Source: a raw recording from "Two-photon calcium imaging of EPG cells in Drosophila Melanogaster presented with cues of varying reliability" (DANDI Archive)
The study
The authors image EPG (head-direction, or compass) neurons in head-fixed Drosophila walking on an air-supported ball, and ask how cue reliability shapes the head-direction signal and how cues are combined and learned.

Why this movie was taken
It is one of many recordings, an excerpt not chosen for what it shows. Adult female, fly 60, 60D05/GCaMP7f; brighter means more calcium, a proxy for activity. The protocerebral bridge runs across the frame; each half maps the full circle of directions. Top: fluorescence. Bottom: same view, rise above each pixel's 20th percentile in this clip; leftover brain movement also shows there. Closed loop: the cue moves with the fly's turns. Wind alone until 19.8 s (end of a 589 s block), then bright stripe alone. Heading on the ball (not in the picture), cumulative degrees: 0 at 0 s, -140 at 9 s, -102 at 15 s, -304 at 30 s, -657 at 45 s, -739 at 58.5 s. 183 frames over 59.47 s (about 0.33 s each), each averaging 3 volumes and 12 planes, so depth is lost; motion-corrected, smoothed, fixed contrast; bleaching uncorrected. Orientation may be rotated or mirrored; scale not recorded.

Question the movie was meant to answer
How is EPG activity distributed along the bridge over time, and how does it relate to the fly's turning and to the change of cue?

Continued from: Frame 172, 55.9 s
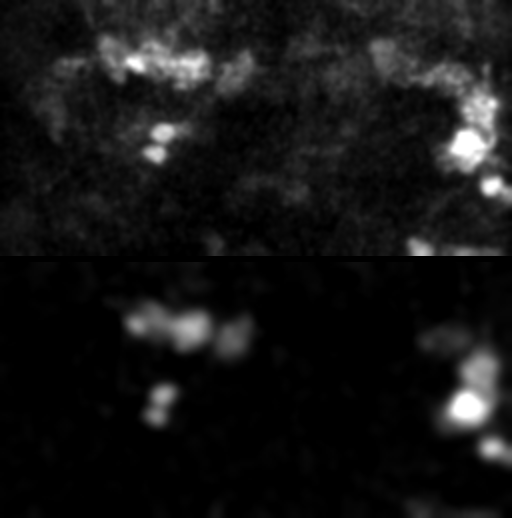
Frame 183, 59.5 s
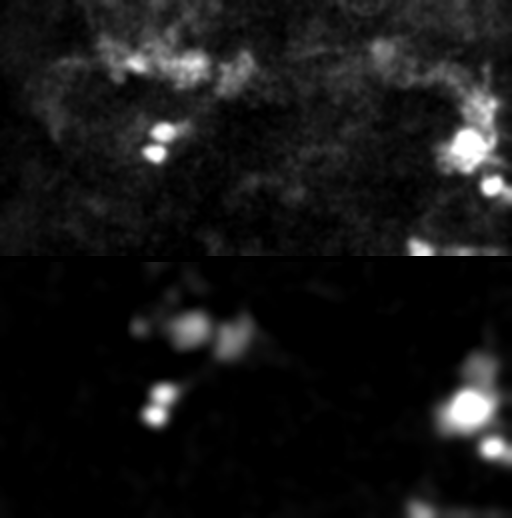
The compass makes a third backward swing, recovers quickly and ends slightly further forward under the stripe. At 56.5 s EPG activity spreads over the first arm's shoulder and the second arm's outer glomeruli as the far lateral ones fall. By 57.2 s both arms have reversed this. A weaker backstep at 58.2 s also recovers, and by 59.5 s the first arm's peak is shared with its more medial neighbour while the shoulder is nearly silent. Alternating turns relayed by PEN neurons, or stripe-driven correction of noise, could produce this; heading sampled every 1.5 s is too slow to show turns this brief.

The bump now roughly matches its place near 8.5 s after two circles, yet heading has changed by only about -620° since then. Most of that excess arose under wind, between about 8.5 and 10.5 s. From 19.5 to 58.5 s bump and heading have each moved close to -590°, so the compass keeps a net gain near one under the stripe and ends about as far ahead of heading as it was just before the switch. In between the gap closed to about 25° at 48 s and reopened, so it wandered rather than settling on a new fixed offset.

The spots below the first arm dip around 56.9 s and brighten most by 58.8 s, one to two seconds after the bump returns, which favours slow heading-tuned calcium over shared depth movement.

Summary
EPG neurons hold the fly's heading as one activity bump on a ring, read out as two matching bumps along the bridge. From other work, recurrent excitation and broad inhibition confine it, PEN neurons shift it during turns (PMC5440168), and ring neurons tie it to visual and wind cues (PMC9477501). Under wind, the bump held until about 5 s and rotated until 8.5 s. It then rocked near the ends of its map (10–18 s) and began rotating forward by 19.0 s, through the switch to the stripe, while overall activity rose. It was back at its starting position by 23 s, crept on with fluctuating strength until about 30 s, and rotated again. Between 35 and 40 s it was weak and spread across the map's seam, crossing abruptly at 40.8 s and then sharpening. It held near its starting position from 43 to 48 s, advanced until 52 s, and then rocked by about one glomerulus until the end. Throughout, activity left one end of each arm and appeared at the other, consistent with one continuous ring.

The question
Distribution is clear: each arm carries one bump, and both move together (0.0, 21.2, 52.0 s), usually agreeing to within half a glomerulus, except for a faint, spread pattern at the seam (38.9 s). The relation to turning is well supported: over the clip the bump rotates about -865° as heading changes by -739°, and the 1.5 s steps of bump and heading correlate (about 0.7), best when the bump is taken a few tenths of a second after heading. Several swings match turns in direction and size (5–6 s, 16.5–19.5 s, 49.5–51 s). The gain is uneven: above one at 7–10 s and near 49 s, about 0.8 between 30 and 45 s (-281° of bump for -353° of heading). The switch at 19.8 s caused no jump; rotation had begun with a turn, and bump and heading then moved equally for over a second. A slow 40° advance beyond heading by 22.5 s could be stripe influence or drift. The rise in activity also began before 19.8 s; another fly that stood still through the same switch showed no such rise, so walking may contribute. One trial cannot show whether the stripe anchored the bump.

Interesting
1. The compass ran about 130° ahead of heading between 7.5 and 10.5 s, still under wind. From 19.5 to 58.5 s bump and heading each moved about -590°, so no net re-anchoring to the stripe is needed, although the gap wandered between roughly 25° and 160° (smallest at 48 s). This is fairly certain; whether wind anchors the bump less firmly is not. Bump phase minus heading across many switches would test it.

2. From about 50 s, backsteps recurred every 1.3–2.0 s (50.0, 51.3, 52.9, 54.9, 56.5, 58.2 s). The swing at 51 s matches a 34° reversal in heading, so corrective turns around a stripe-based heading are plausible; the later ones are too fast for the heading record, and the network may be wavering. The rocking is fairly certain, its cause is not; synchronous high-rate ball yaw and open-loop or darkness trials would separate them.

3. The off-bridge spots brighten at certain bump positions on every pass and lag its returns by one to two seconds, as slow calcium in EPG neurites or cell bodies would. In-plane movement is negligible and diffuse background is steady, but depth movement is not excluded. Confidence is moderate; single-plane analysis with a calcium-insensitive red marker, then single-cell labelling, would test this.

